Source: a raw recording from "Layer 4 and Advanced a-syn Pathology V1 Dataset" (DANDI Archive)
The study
Alpha-synuclein preformed fibrils, which seed Lewy-like aggregates, were injected into mouse primary visual cortex (V1). Neuronal calcium was then imaged in vivo in layer 4 (Scnn1a-Cre:GCaMP8s mice, 3-6 months after injection) and at advanced pathology (Thy1-jRGECO1a mice, 11-13 months).

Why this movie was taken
It is one of many runs, visual stimulation or spontaneous, collected to follow V1 activity. Live mouse 1269, 4 months after injection; whether it received fibrils or was a control is not stated. The run is labelled DG, read as drifting gratings; stimulus times are not stored. Two-photon GCaMP8s, mainly in layer 4 excitatory neurons, brightens when they fire; it does not label aggregates. Left: fluorescence, fixed contrast. Right: same field, dF/F from 0% (black) to +58% (white) against each pixel's 30th percentile in this clip, dim pixels damped; decreases below baseline are not shown. Speckle is noise; embossed edges are tissue motion. 150 frames, 0.4 s apart (four 10 Hz raw frames averaged), 0-59.6 s, from raw frames 29-628 of 1500. Frames were rigidly aligned and smoothed; bleaching was not corrected. No spatial scale; orientation may be rotated or mirrored.

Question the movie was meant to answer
Which cells, if any, change in calcium signal during this part of the run, when, and are changes shared or independent?

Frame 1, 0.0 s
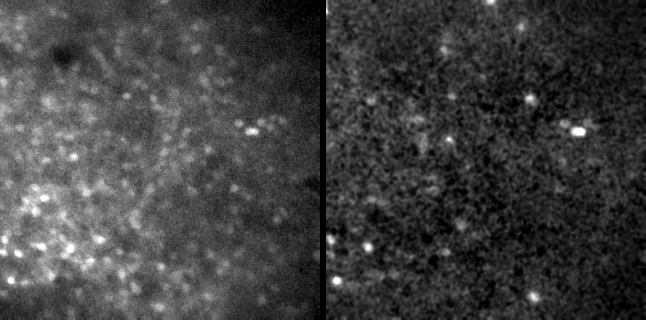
Layer 4 of mouse primary visual cortex receives much of the thalamic input, and its excitatory neurons pass that signal on while exciting one another, with local inhibitory cells, unlabelled here, holding them in check. When a labelled neuron fires, calcium enters through voltage-gated channels and binds GCaMP8s, so the soma brightens quickly and then fades as calcium is pumped out and released from the sensor. In other V1 recordings, gratings drive neurons tuned to their orientation, leaving neighbours quiet. This run asks which cells fire and whether they fire together; fibril-seeded synuclein could alter that, but this animal's treatment is unknown.

At the start, activity is sparse. Many somata are visible by resting fluorescence, densest toward one corner, yet only about ten stand clearly above their own baseline. The strongest is a compact, touching pair of spots, probably two adjacent somata; the others are scattered among silent neighbours. Many bright cells in the dense cluster show little dF/F, so their brightness probably reflects expression, depth or steady calcium rather than a current transient. One small active spot trails a faint thin process, perhaps a dendrite carrying calcium too. The dark round gap is probably a blood vessel. One frame cannot show whether these cells share a drive.

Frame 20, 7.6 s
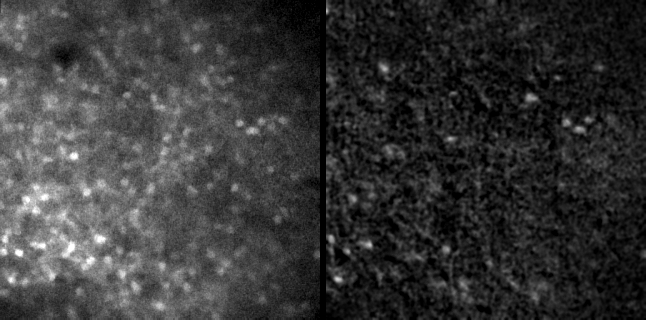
The active neurons follow separate time courses, and several hold raised calcium for the whole interval instead of flashing briefly. The brightest cell pair loses over half of its signal in about five seconds, then settles on a plateau, and now resolves as two dim spots, supporting two adjacent somata. Its immediate neighbour stays moderately active, another on the other side becomes clearer from about 4 s, and a separate cell nearby stays about 30–50% above its baseline throughout.

In the dense cluster, one soma brightens by 2.4 s and fades after 5 s. Another near the edge of the field starts about half above baseline and is only slightly lower at 7.6 s; its apparent flicker mostly follows the background. A cell near the presumed vessel appears by 6.4 s, whereas an early active cell on the far side fades away.

GCaMP8s usually decays within about a second, so signals lasting several seconds probably reflect repeated spikes; slow focus drift could contribute. The field-wide background flicker is not by itself evidence of synchronous firing, and without stimulus times, grating responses cannot be separated from spontaneous activity.

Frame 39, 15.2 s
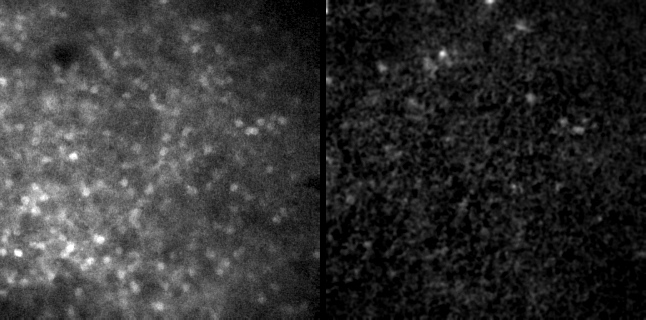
Most firing in this layer 4 patch is sparse and changes hands, while one small group stays raised throughout. Somata in the dense cluster show brief transients until about 11 s, then mostly fall quiet. Elsewhere, one cell in the middle of the field stands out only around 10 s. Another, silent before, brightens strongly at 11.2 s, is weaker by 12.8 s and is gone by 15.2 s, which suggests a short spike burst followed by calcium clearance. A cell beyond the presumed vessel appears by 12.8 s, dims and brightens again, probably from renewed firing, with faint surrounding signal that may be neuropil.

The group containing the adjacent pair dims together near 10 s, recovers by 11–13 s and then weakens, but its members remain above baseline at 15.2 s. The separate cell nearby also still holds about 30–40% above its baseline, far longer than one GCaMP8s transient, so it is probably spiking repeatedly. Shared input or mutual excitation could produce the group's common dip, but so could slight focus shifts, since the cell near the vessel also dips at 10 s and recovers at 11.2 s. No abrupt field-wide event appears.

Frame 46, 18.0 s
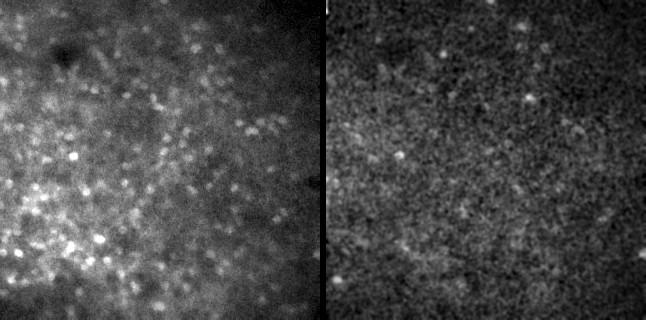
The layer 4 neurons keep handing activity on from cell to cell, now with clearer staggered onsets. One soma in the dense cluster lights up at 15.6 s, peaks by 16.0 s and is nearly gone by 16.8 s, about as expected for a short burst and fast GCaMP8s decay. A different soma near the cluster's edge, already active at the start of the run, flares again at 17.6 s and is just as strong at 18.0 s. A soma just outside the densest part, bright at rest, appears by 17.2 s and levels off at 17.6–18.0 s, so it may be firing repeatedly.

Farther away, one cell peaks at 16.8 s. The long-active cell near the adjacent pair holds its raised signal, while the pair's group fades. The cell beyond the vessel dims at 16.0 s, recovers at 16.8 s and then weakens. These offset time courses favour separate drive over one shared focus shift. The diffuse signal also rises, but unevenly between frames; neuropil activity or tissue movement could explain it, so it does not establish firing of the whole population.

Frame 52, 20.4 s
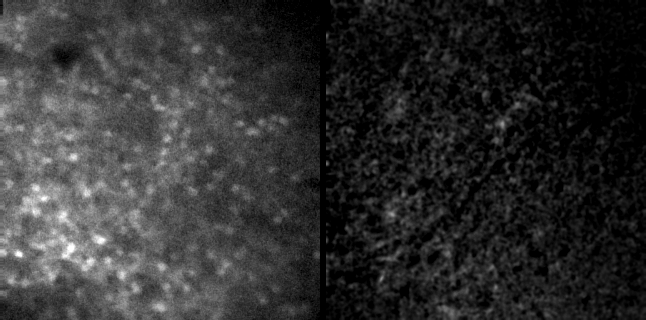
The staggered somatic transients die away here, but the tissue also moves, so this is not clean evidence that layer 4 has gone quiet. The soma near the cluster's edge loses more than half of its signal between 18.0 and 18.4 s, a drop compatible with GCaMP8s decay after a short burst. The soma outside the densest part stays raised through 18.4 s and is lost by 18.8–19.2 s. The adjacent pair's group, raised since the start, reaches baseline near 20 s, and the long-active cell beside it declines over the same seconds, so the longest spell of activity so far is ending.

From 18.4 s, embossed streaks, shifting frame margins and blurred somata indicate brain movement, perhaps from the animal moving or grooming. The field-wide dimming at 20.4 s therefore probably includes cells slipping out of the focal plane, although falling neuropil activity could contribute. One soma in the middle of the field emerges at 20.0 s and persists at 20.4 s; it may be firing, or movement may have brought it into focus.

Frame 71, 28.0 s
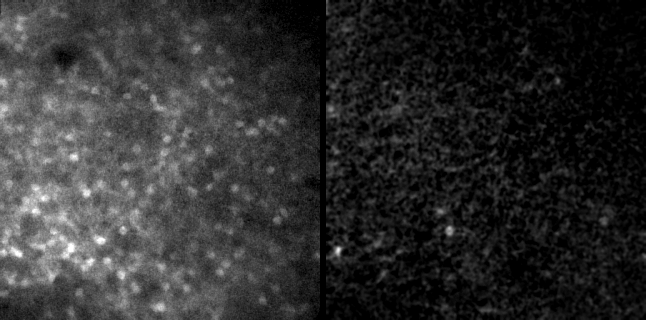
The layer 4 patch returns to sparse, cell-specific firing once the tissue steadies. The middle soma is the only clear signal at 22.8 s, when the other somata are again sharply focused yet stay near or below baseline. That favours firing over a focus artefact for this cell, which then weakens and is lost by 28.0 s.

Activity next appears around the dense cluster. One soma near the field's edge starts to rise at 23.6–24.0 s, peaks at 24.8–25.2 s and remains bright at 28.0 s. Another within the cluster is strongest at 23.6 s and nearly gone by 25.6 s. A soma at the cluster's margin is already weakly raised from 23.6 s, jumps at 25.6 s and has lost about 40% of that peak by 28.0 s, with a weaker neighbour beside it. Such lasting signals probably reflect repeated spikes. The edge, cluster and margin cells first rise within about 0.4 s of each other but peak up to two seconds apart, so shared input followed by separate firing is possible but unproven. The diffuse patch by the vessel rises and falls with the background, so it may be neuropil or movement.

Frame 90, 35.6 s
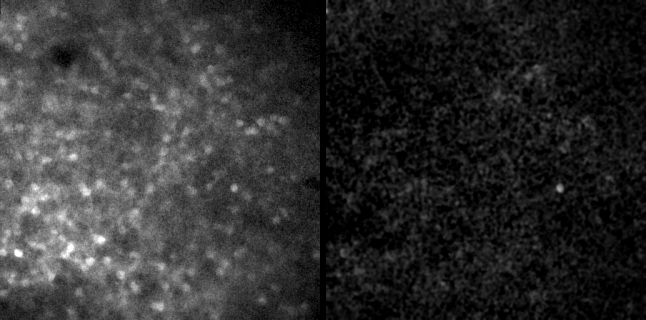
Layer 4 firing passes to other cells again, and one soma far from the dense cluster ends as the clearest active cell. The edge and margin cells both drop sharply by 29.2 s. The margin cell stays faintly visible at 30.4 s, while a bright spot beside the edge cell dips below baseline, so sideways tissue shift may have added to the edge cell's earlier signal.

A different cluster soma flares at 30.0–30.4 s, holds for more than a second and is still weakly visible at 33.2 s, when a neighbour nearer the edge joins it. This slow fade probably reflects continued spiking. The distant soma is faint at 33.2 s, remains detectable at 34.4 s and is bright at 35.6 s, consistent with its firing building up.

The whole field falls below baseline at 32.0 and 34.4 s but recovers between, while somata stay in focus. Between 33.6 and 34.8 s the field loses about 19%, but the contrast of somata against their surroundings falls less, about 12%. A plain brightness change should reduce both alike, so lower neuropil activity is a probable contributor, with slight depth change still possible; individual cells need not have fallen silent together.

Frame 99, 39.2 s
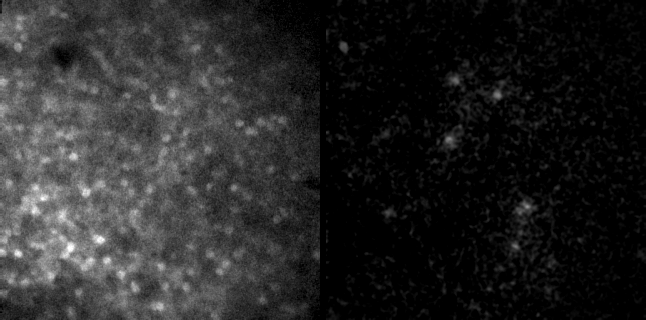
Layer 4 activity moves from one distant soma to a loose set of cells, the nearest this run has come to overlapping activity since the adjacent pair's group. The distant soma drops sharply by 36.0 s and fades over the next seconds, as expected when firing slows and calcium is cleared. A soma beyond the dense cluster appears by 36.8 s, weakens around 38.4 s and is visible again at 39.2 s. A cell in the middle of the field is faint at 37.6 s, clear at 38.0 s and still raised at 39.2 s, probably from continued spiking. A spot beyond the vessel emerges at 38.8 s.

Between 38.8 and 39.2 s, four somata rise together: two toward the vessel side, the returning soma and a neighbour. Most of the field meanwhile falls below baseline, so general brightening cannot explain these signals. A near-shared onset would fit common thalamic input or recurrent excitation, but tissue shift from 38.4 s could also have brought some cells into focus together.

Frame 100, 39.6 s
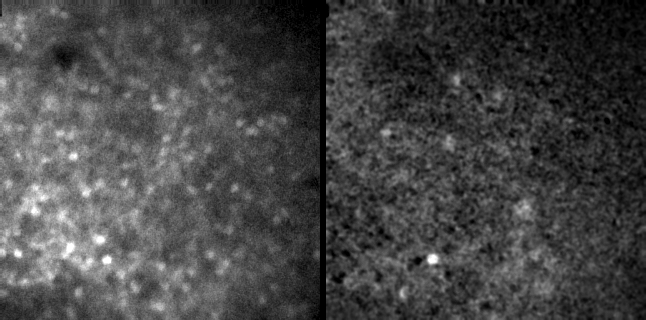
One layer 4 neuron at the margin of the dense cluster, not the margin cell active at 25.6 s, fires strongly, while the loose set of active cells partly persists. Its soma goes from no signal above baseline at 39.2 s to the brightest spot in the field at 39.6 s, and it also brightens by over a third in raw fluorescence. Such a jump within one 0.4 s frame fits a spike burst driving rapid calcium entry, which GCaMP8s is fast enough to report. The dark spot beside it suggests slight tissue shift, but a shift alone is unlikely to explain so compact and strong a rise.

Of the earlier set, the cell beyond the vessel and one near the far side lose about half or more of their signal relative to their surroundings. The other four stay nearly as far above theirs and only look fainter because the background has risen. They rose almost together just before, so a brief shared input remains possible, but the margin cell's onset is separate. The field-wide rise is larger than the contrast between somata and their surroundings gains, so it is more than a brightness change; a surge in neuropil activity is plausible, without showing that the whole population fired.

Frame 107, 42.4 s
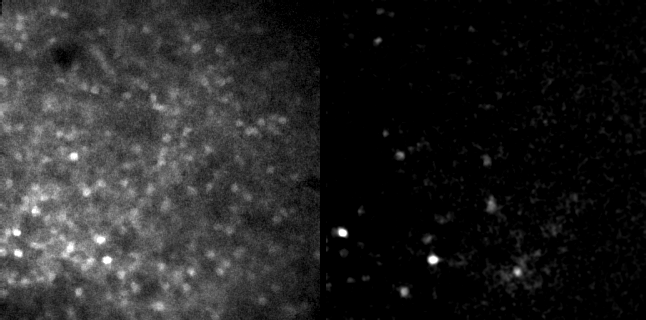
Layer 4 activity now overlaps more than at 39.2 s, with several somata strongly active within about two seconds, though they are recruited one after another. The margin cell stays bright from 39.6 through 42.4 s, outlasting a single GCaMP8s transient, so it is probably still spiking. A soma between the vessel and the dense cluster flares at 40.0 s and has lost about half its signal by 41.6 s; its close neighbour starts at 40.4 s and persists longer. Cells beside and beyond the vessel strengthen around 40.0–40.4 s. A soma below the cluster peaks near 41.2 s, then declines, and one beyond the cluster climbs to a peak near 42.0 s.

Another cell at the field's edge is just emerging at 40.8 s, bright by 41.2–41.6 s and stays so; it lies apart from the edge cell active at 25 s. The diffuse signal stays high through the whole recruitment, as expected if neuropil activity rises with it. At 42.4 s the background collapses, yet the edge and margin cells hold their signal, so general brightening cannot explain them. Clustered but staggered onsets could reflect shared thalamic drive or recurrent excitation; brief movement at 40.8 s may have altered some weaker signals.

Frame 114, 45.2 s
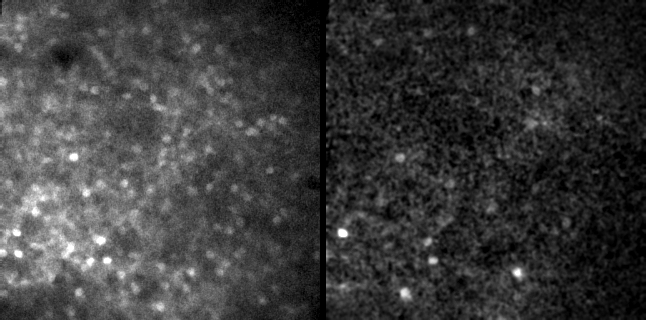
The overlapping layer 4 activity separates into individual time courses. The edge cell stays bright throughout, so it has now lasted about four seconds and is probably spiking repeatedly. The margin cell declines from 42.4 s and is weak by 44.8 s, while the soma beyond the dense cluster, dim at 43.2 s, is compact by 44.0 s and bright through 45.2 s. The soma below the cluster, which flared near 41.2 s, strengthens again to a second peak near 44.8 s. Opposite trends within one field favour cell-specific firing.

The margin cell needs some caution: an adjacent soma, dim at 42.4 s, returns to its resting brightness by 44.0 s as the margin cell fades, and the field shifts then too. Movement or focus may therefore have altered its apparent duration. The background collapse at 42.8 s and its rise by 44.0 s span nearly the whole field and probably include neuropil. They do not account for the two strengthening cells, which also roughly double their brightness above their immediate surroundings between 43.2 and 44.8 s.

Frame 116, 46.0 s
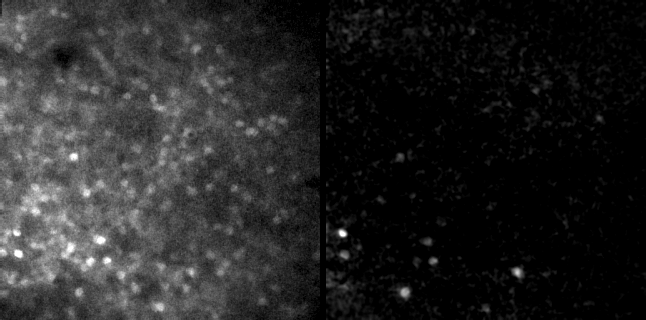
A small set of layer 4 neurons stays active while the field-wide background falls away. The edge cell has now been bright for more than four seconds, dimming only slightly by 46.0 s, and the somata beyond and below the cluster also persist with modest decline. All three probably keep spiking, since calcium from one short burst should have largely cleared, and their signals survive the background collapse.

A neighbour of the edge cell, barely detectable at 45.6 s, is distinct by 46.0 s. It is not newly firing: it stays about 10% above its surroundings in both frames and is simply uncovered as the haze drops. Low, steady activity or a slight shift of a bright cell could produce so small a signal. The two weaker cluster somata and the cell outside it fade without disappearing. The nearly uniform background drop again does not show that the individual neurons fell silent.

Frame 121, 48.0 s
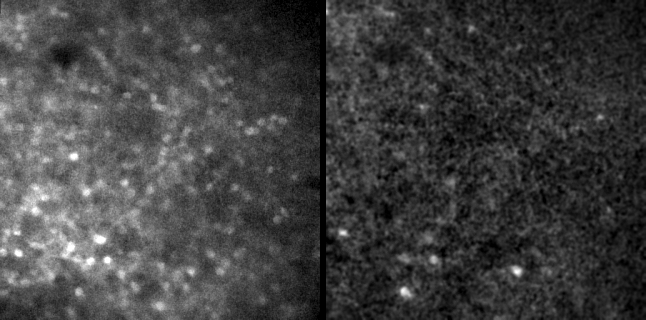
No new neuron clearly joins the active set; the same few layer 4 somata carry on while one or two drop out. The edge cell and the somata beyond and below the cluster stay detectable even at 46.8 s, when almost everything else is below baseline, so their calcium stays elevated, probably through continued spiking. The latter two weaken until about 46.8–47.2 s, then about double their brightness above their immediate surroundings by 48.0 s. The background alone rises less than this, so both probably renew their firing. The edge cell declines by about a third between 45.6 and 46.8 s and then holds level as the field rises.

The edge cell's neighbour stays faintly raised until about 47.2 s and is lost by 48.0 s, consistent with a weak signal ending or with tissue shift. The cell outside the cluster persists weakly to 47.6 s and then merges into the haze. At 48.0 s the whole field has risen by about a quarter since 46.8 s, while somatic contrast gains under a tenth. That mismatch argues against a plain brightness change; rising neuropil activity is probable, with slight depth movement also possible.

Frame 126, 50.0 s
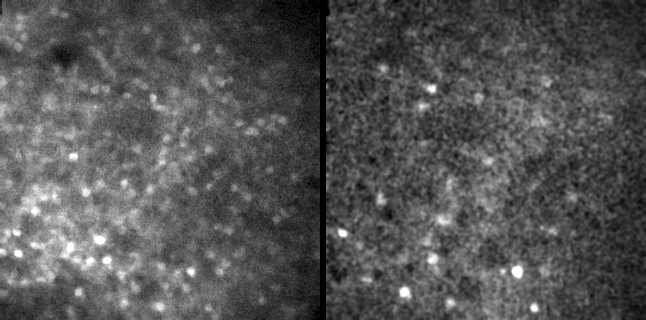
Several scattered layer 4 neurons now begin firing almost together, then follow different courses. As the background drops at 48.4 s, a soma beside the vessel appears abruptly, while a nearby soma and one in the middle of the field, both barely visible at 48.0 s, become clear. The soma beyond the cluster also strengthens and stays bright to 50.0 s, probably through continued spiking. This near-shared onset fits common thalamic drive or recurrent excitation, though a focus change could contribute.

The vessel-side cell fades from 49.2 s and the middle cell is nearly lost by 49.6 s, while a soma toward the far margin lights up at 49.2 s and then weakens. At 50.0 s another soma near the vessel flares, too compact and strong to come from the field-wide rise alone; weaker, hazier spots appearing then are less certain. A bright-dark pair at 49.6 s marks slight tissue shift.

The edge cell recovers from 48.8 s, so its earlier decline was a dip, not the end of its activity.

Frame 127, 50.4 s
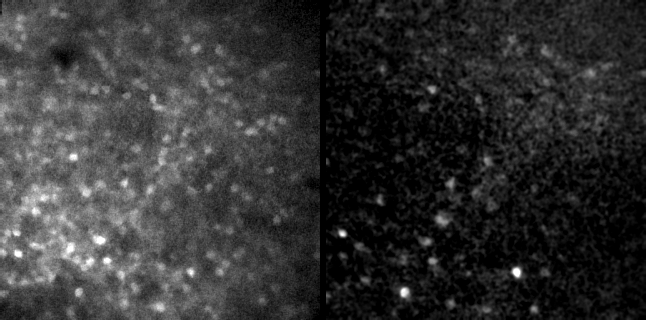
Three layer 4 neurons keep their calcium high while much of the surrounding signal falls away within 0.4 s. The edge cell and the somata below and beyond the cluster stay bright, so these cells are probably still spiking.

The soma near the vessel that flared at 50.0 s is already much weaker, as is the one near the far margin. Part of each loss matches the background drop, but both fall more than the three persistent cells, which fits calcium clearing after short bursts.

Several weaker spots between the cluster and the middle of the field survive the drop, and one is now more compact. At least some are therefore likely to be active somata, weakly co-active, rather than background haze. With them, this is among the moments with the most neurons active at once in the run so far.

The background drop is uneven: it spares the region far from the cluster, where a few somata also look sharper. A uniform brightness change cannot do that. Neuropil activity falling sooner around the cluster, or a slight tilt or depth shift, could; neither means that the population fell silent.

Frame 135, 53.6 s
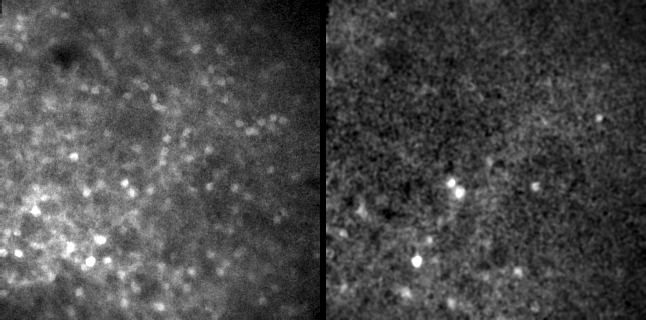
Activity in the layer 4 patch shifts to three neurons: one soma in the dense cluster and two touching somata between the cluster and the middle of the field. One of the pair is the middle soma that fired at 48.4–49.2 s; nearly quiet by 51.6 s, it jumps back within 0.4 s at 52.0 s, which suggests a fresh burst. The cluster soma is just emerging then and is intense by 52.4 s, while the second partner is hazy at 52.4 s and brightest at 53.2 s. All three remain bright at 53.6 s, so they are probably spiking repeatedly. Their staggered but overlapping onsets fit shared thalamic input or recurrent excitation without proving either.

Thin signals beside the cluster soma and running obliquely toward the pair appear around 52.0–53.2 s, then fade while the somata stay bright. They are probably calcium in dendrites or other neurites, but do not show that these cells are connected.

The edge cell and the soma below the cluster weaken by 51.6 s and do not regain their former strength when the background returns, suggesting reduced firing. The soma beyond the cluster stays strong until 52.4 s, then declines.

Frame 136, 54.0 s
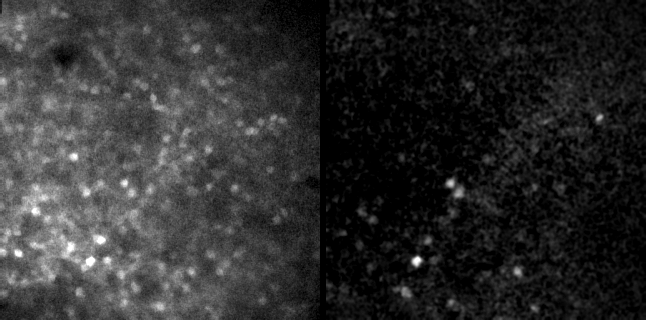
The three-neuron group begins to separate: the cluster soma keeps its calcium high, while the two touching somata weaken. The cluster soma stays intense as the background collapses, so it is probably still spiking, though display saturation hides small changes in it. Of the touching cells, the later-recruited partner loses about a third of its brightness above its surroundings within 0.4 s, which fits slowing spikes and calcium clearance. The first partner loses far less once the background drop is allowed for. Their apparent shared fall is therefore mostly background and is weak evidence of shared input.

A soma far from the cluster holds its signal against the drop, as do two below the cluster, so all three probably remain active. A cell between them and the middle of the field nearly vanishes. A faint spot emerging to one side of the pair could be new firing or slight tissue shift. The background again falls unevenly, least far from the cluster. That rules out a uniform brightness change; regional neuropil activity, a tilt or a depth change remain possible.

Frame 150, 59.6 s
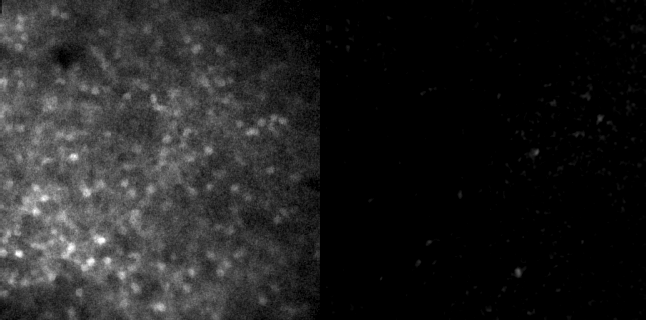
Firing in the three-neuron group winds down, and activity passes to a soma beyond the dense cluster. The cluster soma loses about half its signal by 54.4–54.8 s and does not regain it by 56.0 s although the background has recovered, so its spiking has probably slowed and calcium has cleared. One touching partner is barely detectable by then and the other is hazy, and both are faint by 57.6 s. The far soma instead brightens at 56.0 s and then fades.

The soma beyond the cluster is modest at 56.0 s, strongest at 56.8 s and still bright at 57.6 s as its surroundings darken, which favours renewed firing. It weakens by 58.8 s but remains detectable at 59.6 s, as does a weak middle soma.

The near-total darkening at 58.8–59.6 s spares focus. It is the latest trough of a diffuse rise and fall that has returned about every 4 s since roughly 30 s. Such a rhythm would fit neuropil answering a repeating stimulus, but slow brain-state or depth changes are not excluded. Few somata stand out in this trough, so somatic activity is low as well. The run shows sparse firing with individual time courses, gathered into a few brief spells of overlap; shared drive is plausible but unproven.

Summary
Layer 4 excitatory neurons in V1 receive thalamic input and excite one another under inhibitory control. When they spike, calcium entry brightens GCaMP8s, and the signal fades as calcium is cleared. Here a small, changing minority was active at any moment. A touching pair, probably two somata, was strongest at 0 s, lost over half its signal in about five seconds, then stayed raised with its neighbours until about 20 s, while brief single-cell transients came and went. Movement from 18.4 s obscured activity, and scattered firing resumed. Several cells then overlapped with staggered onsets at 39.6–42.4 s, including a margin and an edge cell different from those active near 25 s. The edge cell stayed active, with a dip, until about 50 s. Several neurons started nearly together at 48.4 s, and about eleven were active near 50 s. A cluster soma and two touching neighbours overlapped at 52.0–54.0 s. By 59.6 s few cells remained above baseline. The field-wide signal changed about twice as much as the contrast of somata against it, which a plain brightness change would not do. Diffuse neuropil activity is a probable contributor; depth changes and altered imaging background are not excluded.

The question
The movie answers this partly. It shows which somata change and when: the touching pair and its neighbours from 0 to about 20 s, edge and margin cells at 42.4 s, and edge cell, vessel-side soma and soma beyond the cluster near 50 s. The activity is mixed. Identities, onsets and durations differ, and trends oppose one another at 42.4–45.2 s, so each cell has its own time course. Yet active cells gathered near 41–42 and 48–51 s more than independent timing would predict, even after allowing for local background. Shared thalamic drive, recurrent excitation or a common change of state or focus could do this. Without stimulus times, grating responses cannot be assigned to cells, and no fibril effect can be inferred.

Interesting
1. The diffuse signal rose and fell about every 3.9–4 s from roughly 30 s onward, but not clearly before. Another mouse's grating run shows almost the same period, neither of two spontaneous runs does, and two further grating runs show none clearly. Grating-driven neuropil is known in layer 2/3, where it is more reliable than nearby somata [PMC5519560], so a stimulus cycle is an attractive explanation. Confidence is moderate in the rhythm, low in its cause. Aligning the run with stimulus logs would test it.

2. The edge cell stayed bright for about 41–51 s, and the soma beyond the cluster for most of 41.6–54 s and again near 57 s, far longer than one GCaMP8s transient. They probably spiked repeatedly; slow calcium clearance is possible. Confidence is moderate. Simultaneous cell-attached recording would separate these, and comparing event durations between fibril and control mice would test for a disease link.

3. Several dense-cluster somata are bright at rest but show little dF/F. High expression, shallow depth or steadily raised calcium could explain this; constant firing would also lift the percentile baseline and hide itself. Confidence in the cause is low. Calcium-insensitive excitation, nuclear-filling checks and matched phospho-synuclein histology could distinguish expression, cell health and pathology.

